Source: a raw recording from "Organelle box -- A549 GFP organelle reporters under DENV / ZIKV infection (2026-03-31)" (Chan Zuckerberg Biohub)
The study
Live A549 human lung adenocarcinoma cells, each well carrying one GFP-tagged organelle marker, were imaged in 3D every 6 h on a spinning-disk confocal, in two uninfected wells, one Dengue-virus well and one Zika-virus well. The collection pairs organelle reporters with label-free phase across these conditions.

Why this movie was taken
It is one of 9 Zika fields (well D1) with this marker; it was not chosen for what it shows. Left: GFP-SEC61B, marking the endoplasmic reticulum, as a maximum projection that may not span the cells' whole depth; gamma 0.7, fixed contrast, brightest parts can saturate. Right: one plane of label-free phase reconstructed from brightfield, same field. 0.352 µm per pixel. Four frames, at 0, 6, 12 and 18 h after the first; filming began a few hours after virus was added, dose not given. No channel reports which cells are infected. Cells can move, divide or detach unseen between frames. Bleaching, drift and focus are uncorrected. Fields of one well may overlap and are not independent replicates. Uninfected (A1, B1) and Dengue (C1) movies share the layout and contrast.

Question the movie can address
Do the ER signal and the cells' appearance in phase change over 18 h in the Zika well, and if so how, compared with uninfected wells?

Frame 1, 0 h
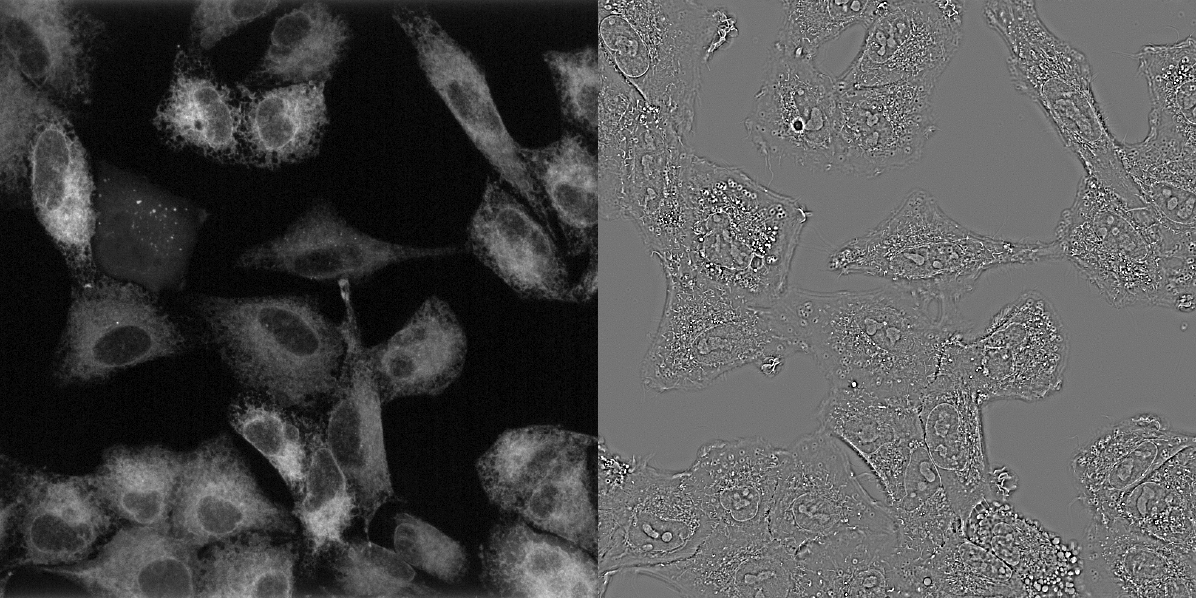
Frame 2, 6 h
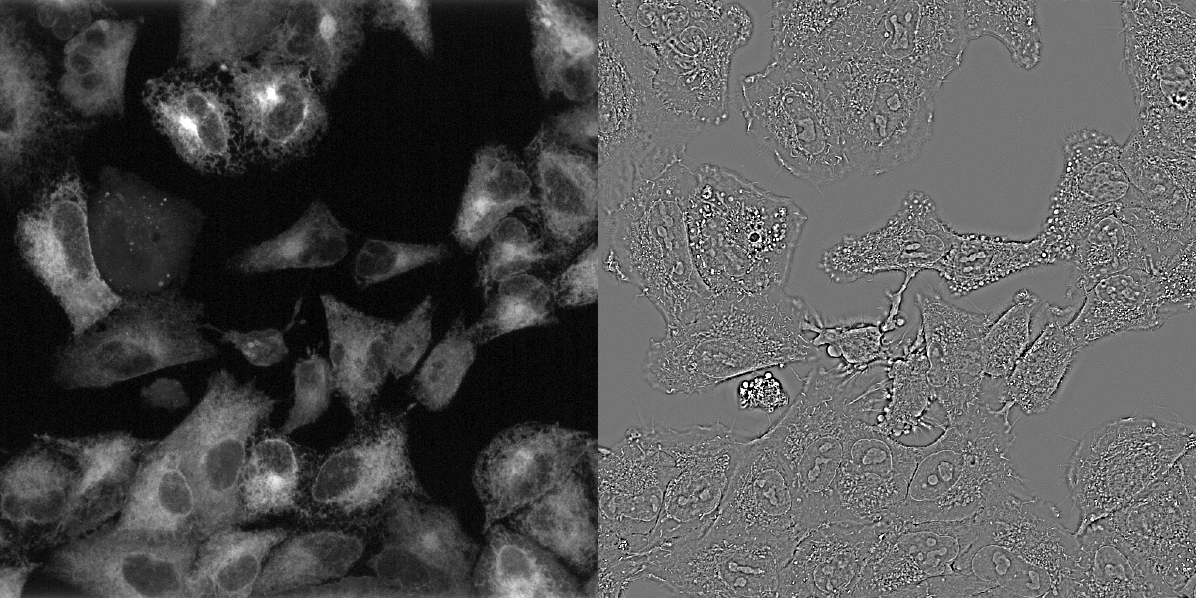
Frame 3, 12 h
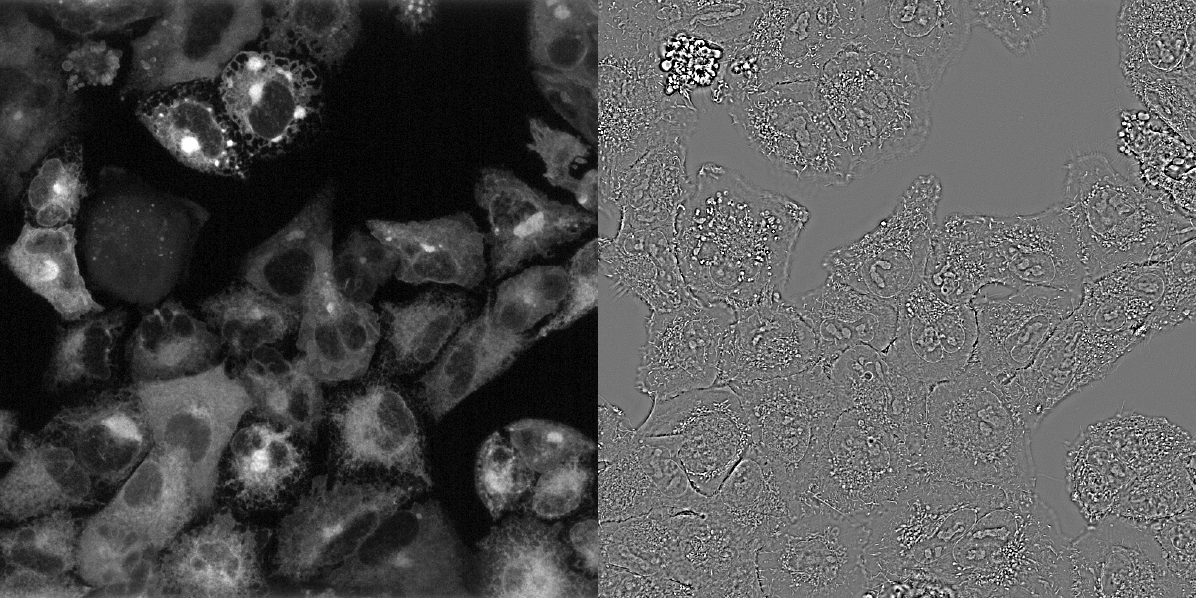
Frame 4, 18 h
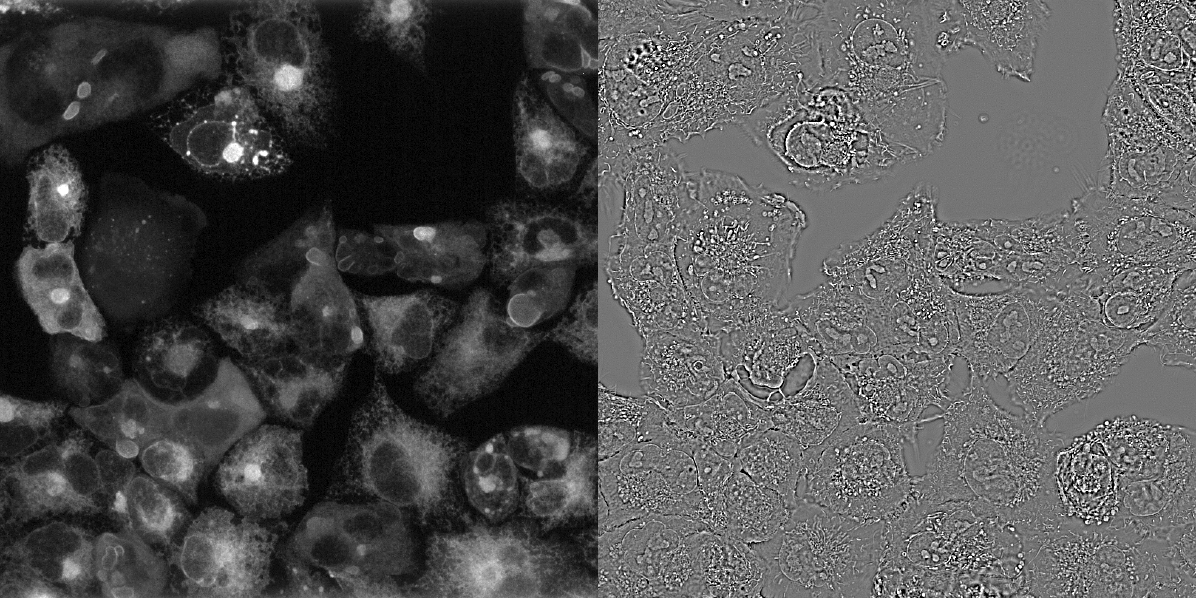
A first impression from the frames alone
Smooth rimmed bodies arise mainly in hazy cells, not in cells with lacy ER. Seen: thin loops at 12 h and several smooth filled or hollow ovals at 18 h, often near a cell edge, in cells whose remaining signal is diffuse. Cells with lacy ER more often hold a bright juxtanuclear mass, though a few cells have both. The notes record these bodies in another Zika field and not in three uninfected ones. Inference: these may be two routes, two infection stages, or collapse of the network into closed ER whorls. Engulfed material and ER-wrapped vacuoles would also look like this.

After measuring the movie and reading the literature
Rimmed bodies cluster in Zika-well cells with hazy ER
In three overlapping-in-kind fields of one Zika well at 18 hours, 29 of 36 smooth, sharply rimmed bodies lay in cells whose endoplasmic reticulum signal looked hazy and 1 of 36 in a cell with a lacy network; what the bodies are, and whether the virus causes them, is untested.

First, what could not be tested. No DNA, lamin or viral-antigen signal and no 3D stack were available, infected cells are unmarked, and I did not count all hazy and lacy cells. Identity and cause are therefore open.

What is seen is an association. In three Zika fields at 18 h, 29 of 36 smooth rimmed bodies lay in hazy surroundings, 1 in lacy, 6 in ambiguous or debris. Of 33 unrimmed masses, 8 were in hazy and 12 in lacy surroundings (p=1e-5; 20/1 v 8/12 after merging neighbours). Two of three fields carry this; in ZIKV_0 there were only 3 rimmed bodies, and 5 of 7 scorable masses were in hazy cells. All fields share one well. No rimmed body was scored in one Dengue and two uninfected movies. In blind crops from 0-12 h, 4 clear picks were all Zika at 12 h, one on debris; doubtful picks included one at 6 h and one in Dengue.

Several measurements went the other way or gave nothing. Annulus texture did not differ between the two body classes (p=0.82), though it hardly separates haze from lace either. Rimmed bodies sit in dimmer surroundings (0.087 v 0.124), so brightness is mixed with haze; brightness-matched patches do differ. Phase-rim strength barely exceeded that of masses (p=0.07), and phase interiors were no smoother than chance. Hazy cells without bodies occur in uninfected fields and at 0 h. Scoring was semi-blind, by one person.

Projection matters. A maximum projection makes a closed shell look filled, stacks overlapping cells and thickens haze, so filled v hollow, inside v on top, and part of the haze could come from it. It is less able to make sharp closed rims, some of which also appear in the separate single-plane phase image (6 named of 36, by eye).

Identity: the nearest opened work is ER whorls, GFP-Sec61b ovals up to 5 um in drug-stressed cells. Most filled ovals fit that or ER vacuoles. A nuclear identity is supported in 1 of 36 scored bodies with a nucleolus-like grain, a few unscored loops, and one cell where a dark nuclear profile at 12 h appears filled and rimmed at 18 h. That is too few to extend to the group. The solid masses match published Zika ER gathering.

I commit, at 45%, to mostly ER-bounded compartments with a minority nuclear. What is left as new is their occurrence, mainly in hazy cells, in this Zika well. Two routes or two stages is undecided. No source paper exists.

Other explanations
1. ER whorls from ER stress (about 30% for most filled ovals). For: GFP-Sec61b ovals up to 5 um in stressed cells; abstract of sustained PERK activation in Zika-infected A549. Against: some bodies exceed 5 um (up to 9.9); 1 of 36 has a nucleolus-like grain. Test needed: electron microscopy; not possible here. 
2. Nuclear lobes or micronuclei as the main identity (about 12%). For: crop 67, the loops, the one filled nucleus. Against: 34-35 of 36 scored bodies show no clear grain; lobed nuclei are common in Dengue and uninfected fields without bright bodies. Small micronuclei need not hold a nucleolus, so absence of a grain is not decisive. Test needed: DNA and lamin. 
3. Dilated ER vacuoles (about 20%). For: reported for Zika (review); a shell would look filled in maximum projection. Against: a large phase-clear vacuolated cell in ZIKV_2 shows GFP-poor vacuoles. 
4. Engulfed or overlying debris (about 15%). For: 1 of 36 scored on debris, crop 231 beside a detached bleb, one 12 h pick on debris. Against: most lie over flat attached cells. Projection cannot say inside or on top. 
5. Visibility or brightness bias (about 25% as a major cause). Rims show better on a dim smooth background, and rimmed bodies do sit in dimmer surroundings (0.087 v 0.124); the texture score found no difference. Against: brightness-matched patches; body contrast 2.6-fold. 
6. Reporter stacking artefact (about 10%): controls carry the same reporter and show none, but infection could interact with it. 
Rivals overlap; numbers need not sum to one.

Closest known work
NEAREST: PMC8026990 (opened in passages): ER whorls in thapsigargin-stressed cells, elongated oval rings up to 5 um labelled by GFP-Sec61b, about 3 per cell. Differs: drug stress, no virus; the passages read do not describe hazy cells. What is left as new is only the occurrence of such rimmed bodies in a Zika well, mostly in hazy-ER cells and apart from the juxtanuclear mass. 
PMC10754076 (opened in passages): Zika concentrates ER into perinuclear compartments, network elsewhere sparser. Matches the masses; no smooth rimmed bodies in the passages read. 
PMC7708840 (opened in passages): Sec61b-GFP U87 cells, dense crescent of tubular matrix at 48 h. Matches the masses. 
PMC13288479 (opened in passages): Zika replication vesicles cluster beside the nucleus in A549, aggresome-like. Matches the masses. 
PMC6971992 (opened in passages): review; ER-derived vacuoles and paraptosis-like death in Zika infection, citing Monel 2017, which I did not open and which could show related bodies. 
PMC8265652 (abstract only): sustained PERK activation in Zika-infected A549. 
PMC9640912 (abstract only): live ER reporter in dengue; not checked. 
PMC6465242, PMC8307504 (abstracts only): collapsing micronuclear envelopes, no virus.

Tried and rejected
Simple blob detection gave 3694 candidates and was dropped as too permissive. Whole-field texture medians gave no usable haze measure, and annulus texture failed to separate the body classes (p=0.82). Phase-rim strength (p=0.07 against masses) and phase interior smoothness (chance level) gave no objective support for a membrane or organelle-free interior. Saturation covers at most 0.4% of pixels and does not explain rims. A fourth Zika field could not be opened. My earlier leaning to a large nuclear share was cut because only 1 of 36 scored bodies has a clear nucleolus-like grain.

